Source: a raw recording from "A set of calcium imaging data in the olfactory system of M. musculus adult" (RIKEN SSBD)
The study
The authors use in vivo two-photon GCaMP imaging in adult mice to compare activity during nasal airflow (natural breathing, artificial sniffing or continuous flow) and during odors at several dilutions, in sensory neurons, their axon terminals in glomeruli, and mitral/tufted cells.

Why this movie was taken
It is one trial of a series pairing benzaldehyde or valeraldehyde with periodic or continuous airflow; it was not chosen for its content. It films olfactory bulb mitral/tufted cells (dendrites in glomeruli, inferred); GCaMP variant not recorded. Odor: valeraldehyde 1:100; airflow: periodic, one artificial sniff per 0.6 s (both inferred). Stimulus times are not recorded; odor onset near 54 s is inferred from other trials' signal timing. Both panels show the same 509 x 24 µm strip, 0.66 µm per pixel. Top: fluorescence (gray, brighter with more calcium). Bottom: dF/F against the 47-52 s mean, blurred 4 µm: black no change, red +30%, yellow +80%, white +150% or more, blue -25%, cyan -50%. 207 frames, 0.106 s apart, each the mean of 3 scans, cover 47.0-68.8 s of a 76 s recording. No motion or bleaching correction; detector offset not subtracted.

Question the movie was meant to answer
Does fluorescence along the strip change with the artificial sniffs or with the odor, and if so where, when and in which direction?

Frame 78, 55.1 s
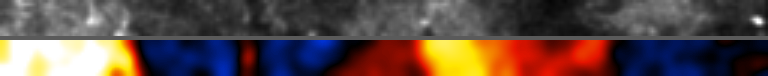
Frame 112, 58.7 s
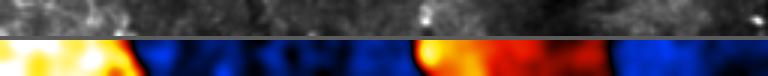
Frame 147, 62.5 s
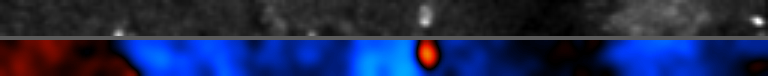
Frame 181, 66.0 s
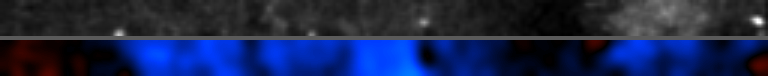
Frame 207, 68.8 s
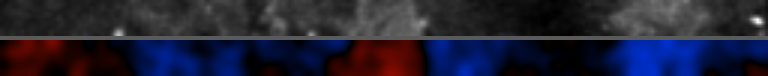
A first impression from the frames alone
The flank of the broad region next to the strongest odor-recruited glomerulus is suppressed more and recovers later than the rest. Seen: before odor this flank pulses much like the rest of the broad region (47.6, 49.4, 51.2 s). From about 57.6 s it is a persistently deeper below-mean patch than most of the region (57.6-60.7, 62.5 s). At 65.6 and 66.3 s the rest of the region pulses above its mean again while the flank barely does. The notes treat the broad region as one unit. Inference: scattered light or blur from the bright far-end tufts would raise dF/F here, not lower it. Local lateral inhibition from the active glomerulus, or a separate small glomerulus with odor-reduced input, is therefore possible. A small tissue shift at the steep border is the main competing explanation.

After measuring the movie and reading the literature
Small low patch inside one smell glomerulus
In one mouse, a small patch inside what appears to be a single cluster of smell-processing nerve endings reads lower than the rest of that cluster during two different odors, whether or not the cluster beside it is strongly active.

The first reader saw the edge of the broad region, next to the valeraldehyde-driven far end, fall further and recover later, and suggested lateral inhibition or a separate small glomerulus.

What cannot be settled comes first: no cell was traced, no input was imaged, axial movement is not measurable in one plane, and everything comes from one strip in one mouse. The cause is untested.

What is seen: the broad region has at least three parts, and the flank is the left part of the first, at 85-165 um. Before odor the flank pulses almost like its unit. During odor it sits 4.8 points lower in the main movie, and 4.3 lower until the end. Its pulses return to 82% of baseline, against 83-88% elsewhere, so it is a lower offset, not lost pulsing. The core is 10-15 um wide, and a second low patch lies about 45 um from the border.

The flank tile is lowest or second lowest of 12 during odor in 6 of 6 movies. It falls below baseline in the 4 periodic movies; in the 2 continuous ones it rises, only less than the rest. Benzaldehyde raises the far end 15-19% instead of 141%, yet in periodic flow the difference is as large or larger. This counts against control by the neighbor's activity, although in benzaldehyde much of the contrast is the rest of the unit rising. Before odor, in 2 of 2 continuous movies, the flank follows its own unit (r=0.83, 0.70) and not the far end (0.04, 0.06).

Could processing make it? The display averages three scans, blurs by 4 um and keeps the detector offset. Blur makes neighboring pixels agree, but shifted maps with the same blur do not reproduce the match between odors (at most 0.06 against 0.77-0.80). Far-end spill would raise the flank, not lower it. Undiluted brightness explains part of the late valeraldehyde difference (rho about -0.6; -11.7 against -8.0 in matched pixels), and a defocus model resembles the late valeraldehyde map (r=0.55) though it predicts too little at the flank. Agreement between periodic and continuous patterns is moderate in odor and poor afterwards.

I therefore infer unequal responses of dendrites within one glomerulus (about 0.55). Sister-cell diversity is established (PMC5890244), and lateral inhibition is reported to be independent of distance (PMC6367436). What remains new is a repeatable patch in one imaged unit; I did not find it in print, but the likely source paper could not be read. A new case of a known kind, with the proposed mechanism not supported.

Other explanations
1. Lateral inhibition from the adjacent far end (about 0.07). For: it borders the far end and is odor-locked. Against: in periodic flow the effect does not scale with far-end activity (141% vs 15%); a second patch lies about 45 um away; no gradient beyond about 110 um. Inhibition from other glomeruli, or less excitatory input to the branch, is not tested and is compatible with the best explanation.

2. Separate small glomerulus (about 0.1). For: a sharp step at 110-120 um in periodic Bz; flank correlation slightly below the within-unit control (0.83 vs 0.88, 0.70 vs 0.78). Against: one block before odor (2 of 2 continuous movies). A neighboring glomerulus sharing the same slow drive is not fully excluded.

3. Movement or focus (about 0.15). In-plane: main-movie landmarks move 0.7 px (0.5 um) or less; a 1 px shift predicts 0.7 points or less at 100-110 um, so too small. Shifts are larger in Bz107 (about 0.9 px) and Bz104 (2.9-3.5 px), so Bz104 is weaker evidence. Axial: a blur model predicts -2.0 and -2.6 at the flank in Val (observed -7.8, -7.2) and the wrong sign in Bz (+0.4 to +1.4); its map correlates 0.17-0.27 with the periodic odor maps but 0.55 with the post-odor Val maps. Real z movement also brings in new structures, which this model omits. Texture pre/post stays 0.92 in the Val111 flank but falls to 0.81-0.83 in periodic Bz and 0.41-0.51 in the Bz rest.

4. Contrast dilution from background (about 0.1 as sole cause). Brightness vs post-odor change rho -0.56, -0.60 in Val. It explains part of the late difference: -11.7 vs -8.0 in matched pixels (Val111), -15.6 vs -11.1 (Val110).

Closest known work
NEAREST, OPENED: PMC5890244 (passages). Sister mitral/tufted cells of one identified glomerulus (M72) give diverse excitatory and inhibitory responses to most of its ligands, benzaldehyde being in the ligand set. Same: unequal output within one glomerulus. Differs: spikes in awake mice, not a spatial map of dendritic calcium. It cites Dhawale 2010 and Kikuta 2013 (not opened). LEFT AS NEW: only that the inequality appears as a repeatable 10-15 um patch in one imaged unit, seen with two odors.

PMC8059884 (passages opened): suppressive M/T calcium responses are nearly always accompanied by reduced glutamate input. Same: suppression in M/T tufts. Differs: whole glomeruli in the passages read.

PMC6367436 (passages opened): lateral inhibition from a few scattered glomeruli, independent of distance up to 1 mm. Electrophysiology, not imaging; against a nearest-neighbor rule.

PMC6175855 (passages opened): one optogenetically driven glomerulus; no subglomerular suppression in the passages read.

Not opened (search entries only): PMC8270923, differing axon activity within single Xenopus larval glomeruli; PMC11908152, differences between M/T glomeruli.

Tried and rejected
No graded suppression by distance from the border in 10 um bins. No selective loss of pulse height. In-plane shift too small in the main movie. Residual correlations in periodic trials gave no clean boundary, being dominated by blur and imperfect removal of the common pulse. The right-hand bright spot is display-saturated; its flux and area were used as a weak focus check: flux within 8-9% of baseline in Val, within 11% in periodic Bz, but up to 20% in continuous Bz. The left and middle spots are contaminated by activity. The blur test treats defocus as blurring only. Not done: frame-by-frame registration, a z-stack, axon or glutamate imaging, continuous-flow valeraldehyde (no such movie offered).

